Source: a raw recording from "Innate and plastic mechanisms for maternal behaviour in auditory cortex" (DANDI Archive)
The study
Isolated mouse pups emit ultrasonic distress calls, and virgin females can learn to retrieve them while co-housed with a mother and litter. The authors imaged calcium in excitatory or inhibitory neurons of the auditory cortex of female mice during pure tones, pup calls and altered calls, to ask how much sensitivity to pup calls is innate and how experience and oxytocin shape it.

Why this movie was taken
It samples inhibitory neurons in the left auditory cortex, in vivo, of a pup-experienced (co-housed) virgin female, C57BL/6, while pitch-shifted versions of a pup call were played. The session label suggests call 61f, listed as a prototype, shifted by 3, 6 and 9 semitones (our reading). Sound times are not stored. Two-photon imaging, one grey panel; a cell brightens as calcium rises with firing; the indicator is not named. The clip runs 0 to 58.11 s, 228 frames about 0.26 s apart, from raw frames 385-618 of 980. A centred running mean of 7 frames (1.8 s) and 1.3 px smoothing blur fast events; fine flickering grain is photon noise. Contrast is fixed; motion and bleaching are not corrected. Scale is not recorded; the picture may be rotated or mirrored.

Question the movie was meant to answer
Does calcium in inhibitory neurons change while pitch-shifted pup calls are played, and if so in which cells and when?

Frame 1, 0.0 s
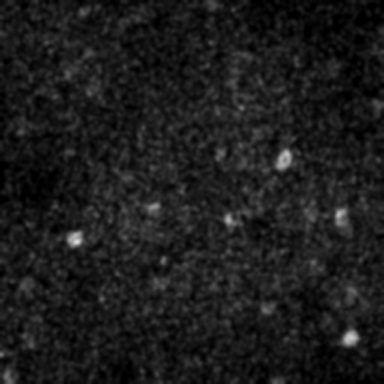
Inhibitory neurons of the auditory cortex, a sparse minority scattered among unlabelled excitatory cells, are being filmed in a female that has lived with a mother and pups. In auditory cortex generally, sound-driven input from the thalamus and neighbouring pyramidal cells makes such interneurons fire; spikes open voltage-gated calcium channels, calcium binds the indicator, and the soma brightens within a fraction of a second, then fades more slowly as calcium is pumped out. The GABA they release limits and sharpens pyramidal responses. Playing a pup call at shifted pitches asks how closely these cells' responses depend on the call's natural frequency, and so whether inhibition could help set which sounds count as a pup call.

At this moment a handful of somata stand out, widely spaced as expected for interneurons, over a dim haze that is probably neuropil and out-of-focus cells. One shows a bright rim around a darker centre, fitting an indicator kept in the cytoplasm and out of the nucleus; the more solid ones may be cut off-centre or filled with indicator. Several fainter bodies sit near background. One frame cannot separate active firing from strong expression or high resting calcium, so these bright cells are only a baseline, and whether a sound is playing is unknown.

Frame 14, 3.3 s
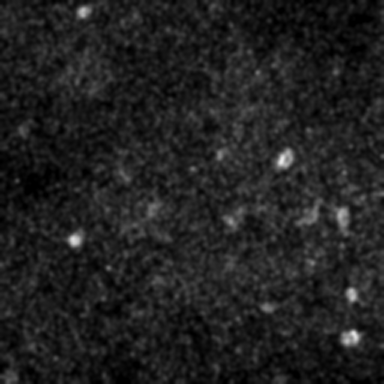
Two interneurons clearly gain calcium, one after the other, while most of their bright neighbours hold steady. A soma that was barely above background, closest to one of the brightest cells, gains calcium within about half a second, peaks near 1.5 s at roughly four times its starting signal, dims by 2.8 s and is still above its starting level at 3.3 s. That rise and slower fall fits a short burst of spikes followed by calcium clearance, though the time averaging stretches its onset. By 2.3 s a second, distant soma that had been faint has brightened, and it is still gaining at 3.3 s. A mid-field soma also brightens slightly by 1.0 s and fades by 3.1 s, so the first cell may not be firing alone. Staggered onsets could mean different preferred call pitches, spontaneous firing or different delays after one shared input, and without sound times none can be shown.

A curved, process-like profile also emerges between two steadier cells. It may be a dendrite filling with calcium, but nearby somata change outline too, so a slight shift in focal depth could have exposed it. The cells bright at the start stay bright, more consistent with high resting signal or sustained firing than with a brief response.

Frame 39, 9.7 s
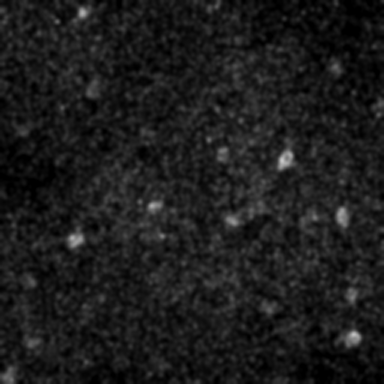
Three interneurons and the diffuse haze across the field gain calcium together, the first sign of a shared drive. From about 3.1 to 4.4 s the soma beside one of the brightest cells rises again, the distant edge soma climbs to a peak near 5 s, and a more central soma starts to brighten. Over the same second the haze, probably the dendrites and axons of these neurons plus out-of-focus somata, rises by nearly a fifth and then largely falls back by 5.6 s. It rises more where neuropil is dense than over dark patches, and the tissue hardly moves sideways, so stray light or displacement fits less well. A sound is one candidate. In other mice sounds also trigger small whisker and body twitches with arousal (PMC13326863), so hearing and arousal cannot be separated here.

The somata outlast the haze, which suggests prolonged or repeated firing: the first stays high to about 7.7 s and is dim by 8.7 s, while the central one peaks near 6.7 s and fades over the next two seconds.

A small soma with a dark, nucleus-like centre appears between 5.4 and 7.7 s at the curved profile, then fades. That profile may therefore have been part of a cell body rather than a dendrite. Neighbouring outlines change too, so focal drift could contribute.

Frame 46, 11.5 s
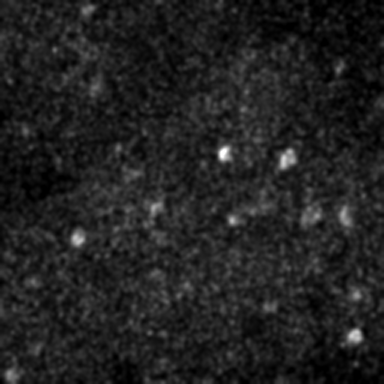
One interneuron goes through the clearest calcium rise of this interval, most likely from a burst of spikes. At 9.7 s its soma is a faint ring. It starts to gain by about 10.2 s, climbs steeply through 10.8 s and by 11.3-11.5 s is among the brightest cells in the field, with no decline yet. The 1.8 s averaging would spread even an abrupt onset into a ramp of this length, so firing may have begun more suddenly than it looks.

A larger, dimmer soma beside the elongated bright cell also fills out from about 10.2 s, but its case is weaker. Over the same period the elongated cell becomes crescent-shaped, the ring-shaped cell loses its clear dark centre, and several somata shift slightly together, suggesting brain movement that changed the optical section. That could expose the larger soma without any firing. It is a less likely explanation for the first cell's much stronger gain, though it may contribute. A link to a call remains untested.

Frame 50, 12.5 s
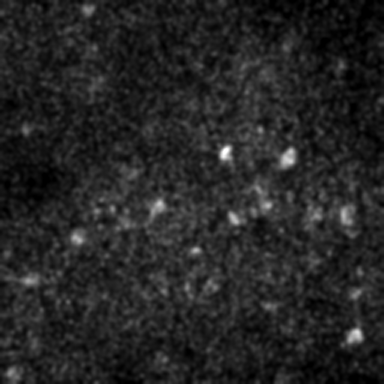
The plane of focus has most likely moved slightly through the tissue, so the same interneurons are now being cut at a different depth. Between 11.8 and 12.5 s, fine structures emerge gradually at widely separated places: a thin process reaching from a mid-field soma toward a bright neighbour, a neurite leaving a soma near the edge, and small compact profiles in the centre that could be dendrites or the caps of cell bodies. Meanwhile that bright neighbour dims, and the crescent-shaped cell opens around a darker, probably nuclear, centre. Firing could add calcium to dendrites and somata, but it would not readily explain gains, losses and altered outlines together.

The larger soma beside the crescent also fades and becomes patchy, which strengthens the earlier view that its appearance came from movement. The two brightest central cells hold nearly steady. A shared input that recruited several interneurons remains possible, but this interval gives no clear evidence of a call response.

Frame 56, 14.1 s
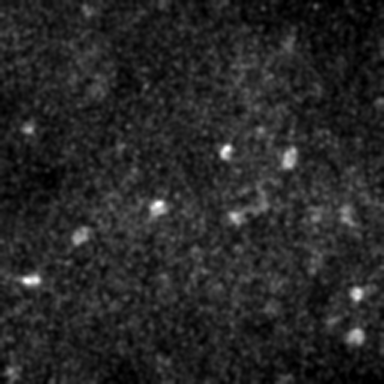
Three widely separated interneurons gain signal in sequence, probably from new spiking mixed with tissue displacement that is now at its largest, about a third of a soma's width sideways from the starting position. The mid-field soma climbs from about 12.8 s and is compact and bright by 13.6 s. The soma with a neurite near the edge rises most steeply between 13.1 and 13.6 s and then holds, while the small soma neighbouring a bright cell gains mainly after 13.6 s and is still bright at 14.1 s. The diffuse haze also reaches a second maximum near 13.8 s, about nine seconds after the first. It has climbed gradually since about 10 s, alongside the displacement, so it looks less like a discrete response than the first rise did.

Meanwhile the mid-field cell's thin process and several small central profiles fade, another cell fills out into a broader oval, and the crescent-shaped cell dims. The brightest central cell dips by about a quarter near 13.3 s and partly recovers. These mixed changes suggest the section itself is changing, so part of each gain may come from cutting nearer a cell's middle. A shared sound-driven or arousal-related input could recruit cells with different delays and move the brain as well, but nothing here separates these causes.

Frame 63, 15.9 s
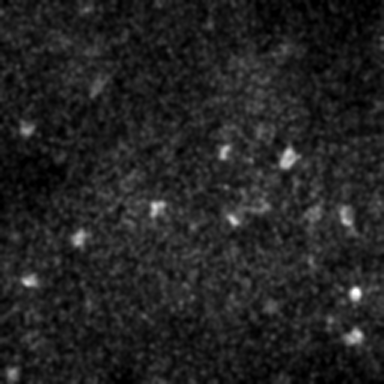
The interneurons' calcium signals and the depth at which they are cut still seem to be changing together, but one cell stands out as a likely firing cell. The smaller soma of a close pair near the edge brightens further by 14.8 s and stays high to 15.9 s with a compact outline, which fits continued spiking, while its partner gains nothing and becomes more irregular. The soma whose neurite reached the opposite edge fades from about 14.3 s, as calcium clearance after its earlier rise would predict, but it also loses that neurite, so part of the decline may be a change of section. The haze falls back from its maximum over the same two seconds.

Elsewhere, outlines change more than a calcium rise would explain: one large soma gains pointed corners, probably dendrite bases, a nearby bright cell narrows to a crescent, and another cell resolves into a soma with a tapering process. Beside the compact central cell, a second curved profile, distinct from the one seen at 3.3 s, closes into a ring at 15.4-15.6 s, as expected of a cell body cut around an unlabelled nucleus rather than a dendrite alone. These mixed directions show no common response of the somata.

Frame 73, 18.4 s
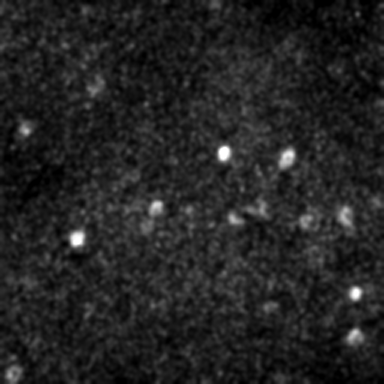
At least three interneurons brighten within about two seconds, probably from firing combined with a return to a section nearer their middles. The large soma gains about a third between 15.5 and 17 s. The cell that had narrowed beside it gains mainly from 16.6 to 17.7 s, filling from a thin crescent into a compact oval that stays very bright to 18.4 s. A distant soma also becomes compact and bright, most steeply between 17.2 and 18.4 s, nearly doubling. Shared input from sound or arousal could explain gains this close together, but so could movement. The diffuse haze does not rise with them, so this is not a repeat of the earlier field-wide rise.

Movement is supported by the large soma losing its pointed corners and by two faint cells resolving into rings around dark, probably nuclear, centres, while the tissue slides part of the way back. A soma near the edge fades from about 16.4 s and is almost lost by 17.7 s, through calcium clearance, a change of section or both. The smaller cell of the close pair stays bright through these changes, which fits sustained firing or a high resting signal better than a brief response. No call response can be assigned.

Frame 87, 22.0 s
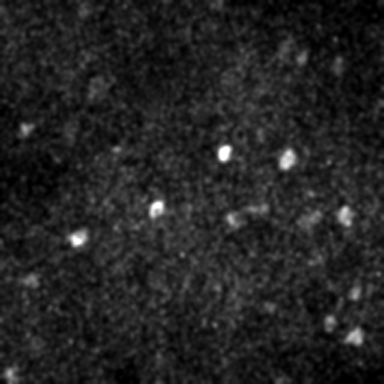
One interneuron probably ends a long bout of firing while another starts one. The smaller soma of the close pair, bright since about 14.8 s, is still bright at 18.9 s, drops steeply by 19.7 s and stays dim but visible, as calcium clearance after spiking stops would predict. Its partner stays bright. This makes the steady high resting signal I allowed at 18.4 s less likely. The mid-field soma, patchy and modest until 20.2 s, climbs from 20.7 s and is among the brighter cells by 22.0 s, its rim surrounding a darker, probably nuclear, centre.

Tissue movement probably contributes to both changes. The mid-field cell's faint neighbour disappears, a ring-shaped soma blurs into a smear, and small somata emerge near the close pair and, far away, from about 19.7 s. The two brightest upper central cells change little. The opposite, staggered changes argue against one common drive, and neither can be tied to a call.

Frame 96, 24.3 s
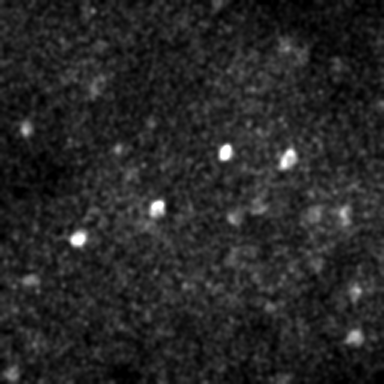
The interneurons show mostly slow changes of section, but toward the end a small soma and the diffuse haze begin to gain signal together. The smaller cell of the close pair dims nearly to background between 22.5 and 23.6 s, then returns by 24.1 s, as the haze starts to climb again from about 23.6 s. Renewed firing under a common input could do both. The soma's outline is irregular at its return, so re-entry into the section could contribute.

Other changes fit the tissue moving through the focal plane. Near the pair, a separate small soma shows a faint ring at 22.5-22.8 s and is nearly gone by 24.3 s. It was not visible before about 20 s and neighbouring outlines change as it goes, so it has probably left the section. The profile beside the compact cell opens again into a small ring by 23.6 s, as at 15.5 s, supporting a cell body around an unlabelled nucleus. The larger cell of the close pair loses its pointed edges, and a very faint, broad ring appears mid-field by 24.1 s.

The mid-field soma that rose before 22.0 s gains slightly more and stays bright, consistent with continued firing, while the brightest central cell is too close to display saturation for its steadiness to mean much.

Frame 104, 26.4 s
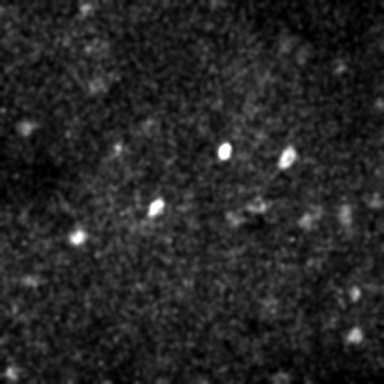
A third field-wide rise in the haze peaks here, and two edge interneurons gain calcium around it. The haze, probably neuropil and out-of-focus cells, is about a tenth above its level at 23.6 s when it peaks near 25.1 s, and then falls. The smaller soma of the close pair peaks near 25.6 s, and the distant edge soma that gained with the first haze rise emerges again from about 24.8 s. The three maxima are about 9 and 11 s apart. In recordings from two other pup-experienced females given pitch-shifted calls, the haze rises about every 10 s at the same place in the frame sequence, whereas a recording from this mouse with ordinary pup calls does not show that rhythm. The rises are therefore probably tied to the playback schedule, through hearing or through arousal and movement triggered by sound. Without sound times this remains an inference.

Movement continues as well. The very faint, broad ring in mid-field dissolves by about 25.6 s, a soma near one edge dims and spreads, one bright central cell turns from rounded to slanted and tapered, and the ring-shaped cell shows a faint, thin extension by 26.1 s, probably a dendrite entering the section. A dim soma below the ring-shaped cell brightens modestly from 25.6 s but also becomes irregular, so its gain may be a change of section. Near-saturation of the brightest central cell hides any response there.

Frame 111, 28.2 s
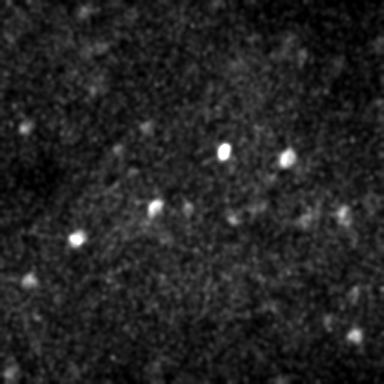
The interneurons are still being cut at slowly changing depths, and no calcium rise clearly stands apart from that movement. From about 27.1 s a small soma emerges beside the slanted bright central cell, while that cell becomes notched. Below the two bright upper cells, an irregular soma fades as its immediate neighbour tightens into a compact spot. The ring-shaped cell loses its dark, probably nuclear, centre and looks rounder, as expected if the section now passes beside the nucleus. By 27.9 s the brightest central cell shows a short, thin process, probably a dendrite entering the plane, although its saturated soma looks unchanged.

The best candidate for firing is a soma near the edge, which climbs gradually from about 27.1 s and is compact by 28.2 s. It also changes from flattened to rounded, so a section nearer its middle could explain the gain. Small somata near the opposite edge fade meanwhile. These mixed gains and losses give no sign of a shared call response.

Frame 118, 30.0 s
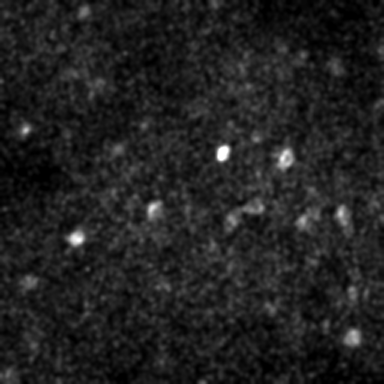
The interneurons are probably being carried back through a section they occupied a few seconds ago, because several changes noted at 28.2 s now reverse together as the tissue slides back toward its starting position. The ring-shaped cell regains a dark, probably nuclear, centre from about 29.4 s, and the small soma beside the slanted cell fades almost to background. Below the two bright upper cells, the irregular soma reappears from about 29.2 s as a tapered body, with a thin extension, probably a dendrite, pointing toward its neighbour. That neighbour spreads from a compact spot into a looser patch. The brightest cell loses its short process while its saturated soma still looks unchanged.

From about 29 s several long-bright cells begin to dim together: the slanted cell loses about a third of its signal by 30.0 s, and the ring-shaped cell and a bright soma across the field each lose nearly a fifth. Somata near two edges weaken as well. A shared fall in firing could do this, but the losses accompany the sideways return, so a shifted section could too. The tapered soma's gain could include new firing, but its altered outline leaves that unproven. No brief shared rise is evident.

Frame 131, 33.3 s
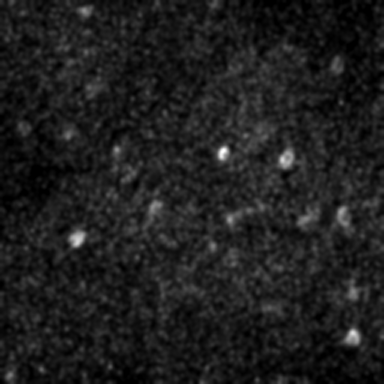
At least five interneurons that had been bright for many seconds now fall together as the tissue settles at a position much nearer to its starting one. The bright soma across the field loses about a third of its signal between 29.4 and 31.5 s, the ring-shaped cell drops to its lower level by 31.0 s, the slanted mid-field cell fades by 33 s, and the soma at the far edge weakens to a faint ring. The brightest central cell dims from about 30.5 s and shows an uneven interior by 32.8 s. A drop in arousal could end firing in many cells and coincide with the brain relaxing back. Equally, the return to an earlier section could remove signal from all of them, and the new internal structure in the central cell points at least partly to that.

Other changes also fit a changing section. Below the two upper cells, the tapered soma opens into a faint ring by about 31.0-31.7 s, then collapses to a thin strand reaching its compact neighbour by 33.3 s, as if a plane passed through the cytoplasm around an unlabelled nucleus and then left the soma. The elongated cell and a distant faint soma also resolve into rings by about 32.3 s. One edge soma brightens after 31.0 s while becoming pointed, so firing there is possible but unproven.

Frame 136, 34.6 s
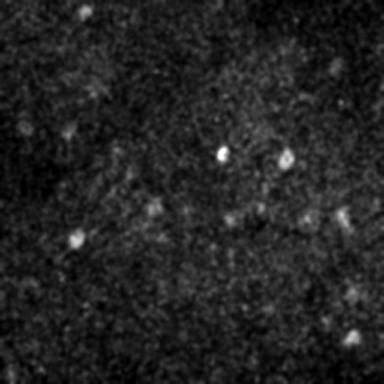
Several interneurons and the diffuse haze begin to gain signal together near the end of this interval. From about 33.6 s the haze climbs by about an eighth by 34.6 s, some ten seconds after its rise at 23.6 s, which fits the playback-linked rhythm inferred earlier. Over the same second the brightest central cell and the ring-shaped cell each gain about a quarter, and the distant edge soma that joined two earlier haze rises doubles and becomes rounder. The tissue hardly moves sideways, so a common neural input is plausible, though depth may still change.

That depth does change is shown elsewhere. The strand left by the tapered soma breaks up from about 33.8 s, and by 34.6 s only two small spots remain, one at its compact neighbour and one at its far end, as expected if a thin process or cell edge tilts out of the plane. The elongated cell turns from an open ring into a solid, slanted body with a tapering end. Across the field, a steadily bright soma gains faint, thin extensions by 34.3-34.6 s, probably dendrites entering the plane. Whether sound, arousal or both drive the common rise cannot be decided here.

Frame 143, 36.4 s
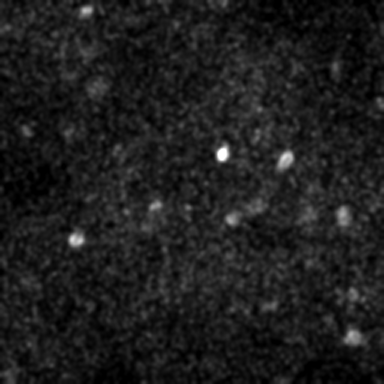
A shared rise in calcium signal passes its peak here and subsides at different speeds. The haze peaks near 35.1 s and is back below its starting level by 36.4 s, so the field-wide event lasts about two and a half seconds, part of it added by averaging. The ring-shaped cell peaks with it and falls. The distant edge soma peaks near 35.5 s and is declining by 36.4 s. The brightest central cell regains a solid, saturated interior by about 35.3 s and is still high at 36.4 s, so its calcium either clears more slowly or its firing continues. These joint gains, about ten seconds after the previous haze maximum, support a common playback-linked input, whether auditory or arousal-related.

Depth shifts still mix with the signal. A return to an earlier section could also have filled the central cell, and saturation hides its true peak. Between 34.8 and 35.8 s the far spot left by the tapered soma's strand spreads into a faint, broad patch, so part of that soma is probably re-entering the section. The elongated cell changes from slanted to an upright oval, while a soma between it and the patch fades. Most other cells, including the steadily bright soma across the field, do not join the rise.

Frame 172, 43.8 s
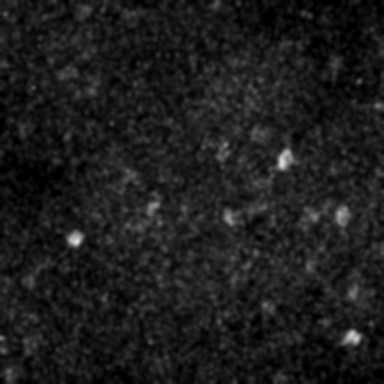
The brightest central interneuron is probably coming down from a long period of high calcium, the clearest activity-like change for many seconds. Its soma leaves saturation by about 38 s, loses most of its signal by 39.9 s, then fades more slowly to a faint, mottled outline by 43.8 s, without shifting position. The nearby ring-shaped cell and the bright somata on opposite sides of the field keep most of their signal, so bleaching or a general loss of focus is a poor explanation. Local depth change could still contribute, since the soma also narrows and the ring-shaped cell changes outline.

A fall lasting several seconds is slow for simple clearance after a single burst, so firing probably tapered off, perhaps through lost excitation or inhibition from other interneurons. A soma at the far edge fades too, mainly before 40 s, but most cells do not follow. Because this central cell was only a faint ring before 10 s, stable strong expression cannot by itself explain its long brightness. The diffuse haze meanwhile sits near its lowest level until about 43 s, so the fall does not belong to a field-wide rise. Its cause, including any call, remains unknown.

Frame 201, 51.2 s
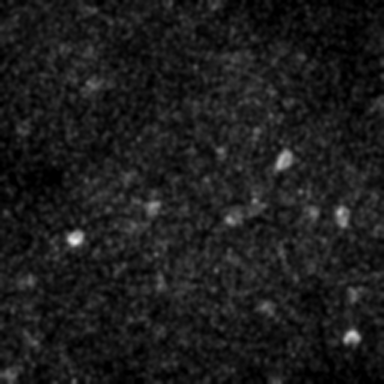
Another brief field-wide rise interrupts an otherwise quiet stretch of interneuron activity. The haze, lowest just before this interval, climbs about a tenth to a peak near 45.3 s and is back down by about 47 s. It comes about ten seconds after the previous one, again with almost no sideways movement, which strengthens the case for a playback-linked input to neuropil and out-of-focus cells. Few somata follow strongly. The smaller cell of the close pair gains faintly until about 46 s, and the once-bright central cell recovers slightly as a small, dim spot around 46-47.6 s before weakening to a faint remnant by 51.2 s. A little firing could explain both, though depth changes could too.

The ring-shaped cell alternates between an open ring and a more solid oval, so the tissue is moving back and forth in depth. A central cell merely displaced by such movement might be expected to return at times to its old brightness, so its persistent dimness modestly favours firing having stopped, although slow drift out of the section remains possible. The bright soma near a far edge opens into a crescent around a darker, probably nuclear, centre by 51.2 s. After 47.5 s the haze stays flat and no cells brighten together.

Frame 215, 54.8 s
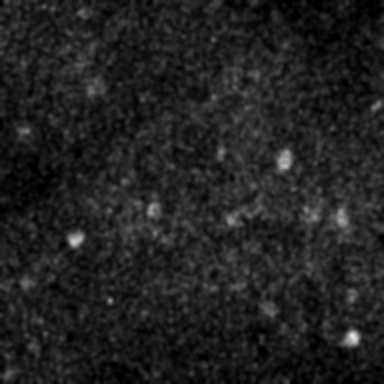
The interneurons stay quiet until the last second, when the haze rises steeply again. From about 54.0 s the diffuse signal of neuropil and out-of-focus cells climbs by about 15% by 54.8 s and has not yet peaked. The previous rise began about ten seconds earlier, so this fits the same rhythm and probably the same playback-linked input. Before it the haze is flat for several seconds, showing that the rises are discrete events rather than continuous fluctuation.

Among the somata, the best candidate for independent firing is the ring-shaped cell, whose rim brightens modestly from about 52.5 to 53.5 s before the soma becomes a dimmer, more even oval. A few extra spikes could do this, but its dark, probably nuclear, centre appears and disappears over the same period, so a changed section is enough to explain it. The far-edge crescent also fills into a compact body by 54.8 s, as expected if the plane moves off its nucleus, while the strand beside the compact cell fades by 53.0 s and then returns.

The once-brightest central cell shows again as a faint patch from about 53.0 s but stays dim. Part of it is therefore probably still in the plane, which modestly strengthens the view that its calcium has fallen because firing stopped.

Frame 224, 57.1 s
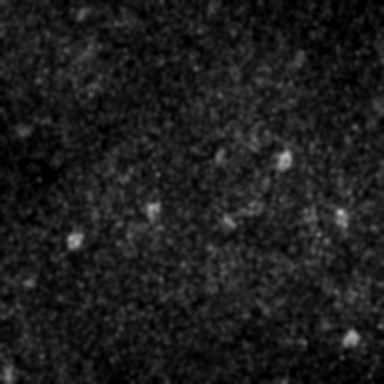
The field-wide haze peaks near 55.6 s, nearly a fifth above its earlier level, and is almost gone by 57.1 s, completing another rise about ten seconds after the last. One interneuron near an edge follows it closely: its soma, faint at 54 s, roughly triples its signal by 55.6 s and falls as the haze does. This is the cell that showed a neurite around 13 s, near an earlier haze maximum, so it may be among those recruited by the common input. It is less likely that movement alone exposed it, but some sideways and depth change does occur here. The mismatch between strong haze and few responding somata suggests that the input reaches many fibres or out-of-focus cells while driving only some of these somata.

Depth change appears in the strand beside the compact cell, which curls into a small, faint ring by about 56.3-56.8 s and then weakens. It opened into a ring near 15.5, 23.6 and 31 s as well, so the strand is probably the cytoplasmic rim of that soma, cut beside its unlabelled nucleus. The far-edge soma and a bright soma across the field dim modestly as the haze falls, through less calcium, a shifted section or both. A faint soma in the lower field fades by about 56.8 s.

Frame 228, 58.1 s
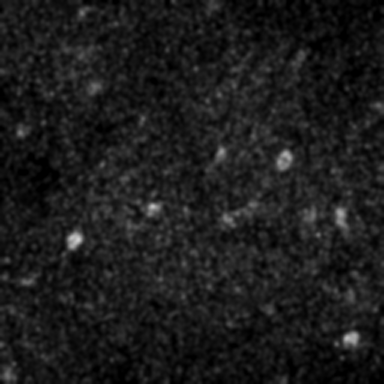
The interneurons end the clip quiet, with the haze back at its low level and the tissue still shifting in depth. The ring-shaped cell opens around a dark, probably nuclear, centre by 57.9 s. Over the same second, the elongated cell gains a short tail from 57.6 s, and the small ring beside the compact cell flattens back into a strand. That repeats the ring-to-strand change seen near 33 s, supporting the strand as the rim of a soma.

The once-brightest central cell becomes slightly brighter and more compact, with a faint extension by 58.1 s. A little renewed firing could explain this, but so could its re-entry into the section, which keeps open the possibility that depth contributed to its long dimness.

Across the clip, individual interneurons probably fired at different times, some of them around field-wide haze rises that recurred about every ten seconds, near 4, 14, 25, 35, 45 and 56 s. That regularity probably reflects the playback schedule and so a shared sound-linked response, seen mainly in neuropil and out-of-focus cells. Without sound times, an auditory response cannot be separated from sound-triggered arousal or movement, and no pitch preference can be assigned.

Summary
Inhibitory interneurons in auditory cortex release GABA, which limits and sharpens pyramidal responses. Their spikes admit calcium, so firing brightens the soma and clearance dims it over seconds. The diffuse haze, probably their neuropil plus out-of-focus cells, rises across the field about every 10 s, near 4, 14, 25, 35, 45 and 56 s, by roughly 10-20% in the five rises that stand out as discrete. A few somata gain around some rises, for example two edge cells at 4-5 and 25-26 s, but most do not follow consistently. One central soma, faint at 0.0 s, brightens at 10.2-11.5 s, is saturated for most of 18-37 s with a dip near 33 s, then falls from about 37 to 43.8 s and stays dim. Several other cells were also brightest between about 17 and 29 s, while the tissue was displaced, and fell together at 29-33 s as it slid back. Tissue movement repeatedly opened somata into rings around unlabelled nuclei, exposed processes and hid cells, so many individual changes remain ambiguous.

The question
The movie answers this partly. Calcium probably changes in the neuropil of these inhibitory neurons on a schedule tied to the playback. Recordings from two other mice given pitch-shifted calls show haze rises with the same spacing and at the same point in the frame sequence. A recording from this mouse with ordinary pup calls, and recordings from two further mice given other pup-call sets, do not. Among somata, the small soma of the close pair (1-9 s, 14-19 s, 25 s), the distant edge soma (5 and 35 s), the central soma (6.7 s and 11-37 s) and the edge soma with a neurite (13.6 and 55.6 s) are the best candidates for activity. Sound times are missing, so an auditory response cannot be separated from arousal or movement triggered by sound, and nothing here shows how responses depend on pitch shift. Averaging hides brief responses, and depth shifts mimic gains and losses.

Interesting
1. The haze responds regularly while the somata respond selectively and inconsistently. The common input may reach dendrites, axons and unseen cells, with only some somata driven at each pitch. Alternatively each sound may trigger a twitch and arousal, as tones do in other mice (PMC13326863). Confidence is moderate that the rises follow the schedule and low for the mechanism. Align unaveraged traces to logged sound times, film the face and pupil, and include silent trials.

2. The central interneuron's signal stayed high for over 20 s. This could reflect sustained excitation or a change in brain state, and its fall could reflect inhibition by other interneurons. Confidence is moderate, because depth may contribute. Volumetric imaging with a calcium-independent reference label, or targeted recording, would test it.

3. Several scattered cells were bright together at about 17-29 s and dimmed together as the tissue returned. Arousal or body movement might drive a subset of interneurons and move the brain; equally, displacement alone could expose those cells. In auditory cortex elsewhere, individual somatostatin cells rise or fall with arousal (PMC10216262), so a mixed response would be expected. Confidence is low. Film pupil and running with motion-corrected imaging, then identify subtypes such as VIP, somatostatin and parvalbumin cells.

